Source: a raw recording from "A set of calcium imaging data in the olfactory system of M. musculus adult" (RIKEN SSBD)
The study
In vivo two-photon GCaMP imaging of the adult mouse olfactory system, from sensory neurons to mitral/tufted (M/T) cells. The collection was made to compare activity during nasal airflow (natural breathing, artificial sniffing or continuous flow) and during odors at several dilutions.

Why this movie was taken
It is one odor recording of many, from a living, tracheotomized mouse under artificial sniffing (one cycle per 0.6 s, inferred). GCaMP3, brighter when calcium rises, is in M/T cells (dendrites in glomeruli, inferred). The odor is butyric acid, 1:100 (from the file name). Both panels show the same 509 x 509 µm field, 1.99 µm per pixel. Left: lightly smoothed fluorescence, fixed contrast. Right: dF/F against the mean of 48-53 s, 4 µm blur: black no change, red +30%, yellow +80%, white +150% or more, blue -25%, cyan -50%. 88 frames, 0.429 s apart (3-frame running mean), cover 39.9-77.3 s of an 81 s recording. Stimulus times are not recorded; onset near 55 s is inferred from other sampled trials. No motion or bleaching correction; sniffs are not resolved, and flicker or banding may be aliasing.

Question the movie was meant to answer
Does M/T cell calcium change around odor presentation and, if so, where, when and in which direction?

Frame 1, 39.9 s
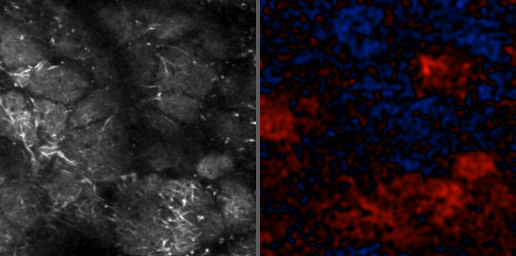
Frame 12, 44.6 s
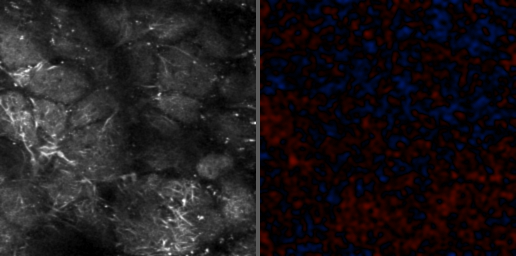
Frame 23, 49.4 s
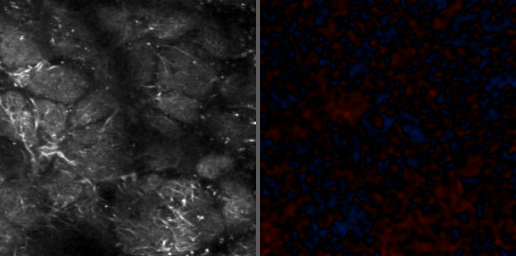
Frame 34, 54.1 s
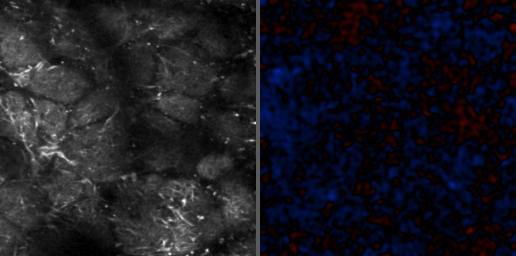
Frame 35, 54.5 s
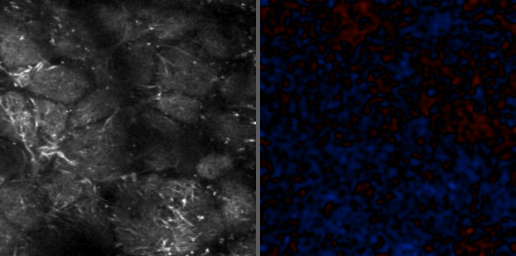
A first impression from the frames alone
The map of resting activity resembles the later suppression map. Seen: three of the four domains raised at 39.9 s (isolated, field-edge, part of the dendrite-rich area) drift down before odor and contain the clearest reductions from about 56.7 s to the end. The upper-edge patches also fluctuate as units before odor (near 39.9, 45.1, 48.1 and 54.5 s) and end about 10% low. The fourth raised domain, the large glomerulus bordering the oval one, is an exception: it is excited, then returns to reference. Established: suppressed M/T calcium elsewhere usually came with less glutamate input (PMC8059884). Inference: high tonic, airflow-linked calcium may leave a glomerulus room to fall, so resting state rather than receptor tuning may predict suppression. The slow fall before odor could be the start of the same process.

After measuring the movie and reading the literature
Odor "suppression" follows lost resting activity across repeats
In one field of one mouse, all 8 image regions (of 65) that dimmed after an odor had lost resting activity by two later recordings and no longer dimmed, although they ended at almost the same brightness; whether the odor caused that loss is untested.

What could not be tested comes first. There is no airflow-free recording, no clean-air trial between odors, no second odor or animal, and the source paper was not readable. The cause of the resting activity, and of its loss, is therefore open.

The late falls are real. The isolated glomerulus ends 62% below its pre-odor level, the edge 38%, the dendrite-rich center 31%; drift, saturation, repeated frames and focus do not explain them.

The title's resemblance is weak. Frame 1 is mostly sniff phase, a 0.66 Hz alias made by slow scanning, explaining 76% of its pattern. Against spatially shifted maps it matches the late map significantly in 0 of 3 trials. Raw brightness predicts nothing in 3 of 3 trials, and the slow pre-odor slope predicts in 1 of 3. Relative sniff-rhythm amplitude does predict a lower late change in 3 of 3 trials (tiles: rho -0.43, -0.34, -0.23), with no similar relation at seven other frequencies. Outside the suppressed segments this holds only in trial 7.

The strongest evidence is across repeats. In 8 of 8 suppressed segments resting level falls from trial 7 to 8 to 9 and the suppression shrinks; suppressed segments number 8, 2, 0 of 65. In 7 of 8 the late level is more constant than the start (median spread 2.6% against 11.4%). Choosing segments by baseline change alone gives late convergence in 14 of 14 falling and 13 of 15 rising ones, and response-blind tiles agree (57 of 58 falling). References stay constant.

Several measurements narrow this. Only 3 of 8 segments change sign during odor; the isolated glomerulus is one, changing by -13.6, +12.1 and +14.9 units in the three trials. Half of the segments with a lost baseline, 7 of 14, were never suppressed. Over all 65 segments convergence is near chance, 38 of 65. The rhythm drops after odor in 8, 6 and 3 of 8 suppressed segments, so odor does not consistently silence it. The early peak still carries baseline differences.

I conclude that, for these eight segments in three trials, resting state governs how much suppression is seen. It is not sufficient, and nothing shows it acts 'rather than receptor tuning'. Lingering butyric acid, an aftereffect of trial 7 or drifting brain state could each have lowered the baseline.

The principle is known: single rat mitral cells show inhibition only when active and clear excitation when silent (PMC4254087), and a basal glomerular map permitting decreases has been described (PMC13116878). What was not found in print is a glomerulus reaching a common level from different starts, with a sign flip in a minority.

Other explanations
1. Residual odor. Lingering butyric acid holds these glomeruli down before trials 8-9. For: end-change in trial 7 predicts next baseline change (r 0.63; the two share the trial-7 baseline, which inflates r) and the diagonal glomerulus starts trials 8-9 brighter (45.4 -> 54.6). Against: nothing direct. Explains why baseline fell. 0.45.
2. Slow spontaneous or anesthesia-state drift, including long mitral bursts (PMC4254087). For: level was already falling before odor and falls again 8->9. Against: selective, 14 segments fall and 15 rise over 10%. 0.4 as cause of the lost baseline.
3. Bleaching, focus or gain. Against: sharpness, drift, references and end images (r 0.97-0.99) match across trials. 0.03.
4. Shared reference noise or regression to the mean from choosing suppressed segments in trial 7. Against: selecting on baseline change alone and response-blind tiles give the same convergence. That selection also picks a large pre-odor spread, so part of 'late<pre' is expected; absolute late CV of 2-3%, equal to stable segments, is the stronger fact. 0.05.
5. Lateral or OSN inhibition as mechanism of the fall: not distinguishable.
6. 'Slow fall is the start of the same process': slope predicts only in 1 of 3 trials. 0.15.

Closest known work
PMC4254087 (opened), nearest: anesthetized rat single mitral cells with >100 s bursts, mostly respiration-entrained; excitations clear in silent periods, inhibitions evident only in active periods. Same: resting state decides which response is visible. Left as new: glomerulus-level M/T calcium in mouse, a shared late absolute level from different starts (7 of 8 segments), a during-odor sign flip (3 of 8), and resting activity lower in later recordings, whereas that paper's illustrated burst resumed after inhibition.
PMC13116878 (opened): stable, inhomogeneous, partly airflow-driven basal glomerular map in awake mice; says basal activity permits graded decreases. Differs: passages read do not test it as a predictor of suppression; map stable there.
PMC8059884 (opened): suppressive M/T calcium usually with reduced glutamate; no resting-state predictor in passages read.
PMC4585128 (opened): 30 s odor lowers later excitatory responses for minutes, peripheral; not resting level.
PMC5719977 (opened): responses depend on an imposed odor background.
PMC11908152 (opened): model allows suppression of spontaneously active OSN input. PMC10157098 (opened): brain state reshapes responses, stable within state. PMC7335155 (opened): OSN antagonism.

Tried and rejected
Raw resting brightness as predictor: none in 3 of 3 trials. Pre-odor slope: 1 of 3 trials. Frame 1 as a resting-level map: mostly aliased sniff phase, shift-null p 0.07, 0.48, 0.25. Other frequencies as predictor: no consistent negative relation, so the 0.66 Hz result is not general noise. General sign flip: rejected, 3 of 8. General loss of rhythm after odor: 8, 6, 3 of 8 in the three trials. Motion, saturation, repeated frames, focus, gain rejected. Could processing have made it? The 3-frame mean attenuates a 1.667 Hz sniff to 0.19 of its amplitude and slow scanning aliases it to 0.66 Hz: this made the frame-1 map, but not 3-60% changes in window averages. Gamma was inverted; an unsubtracted offset alters percentages, not absolute order or convergence. Single plane and the 39.9-77.3 s excerpt hide earlier events and out-of-plane tissue. First segmentation failed on a software argument; it uses response features, hence the response-blind tiles. Searches 17-19 gave no closer precedent; 22 found PMC4254087.

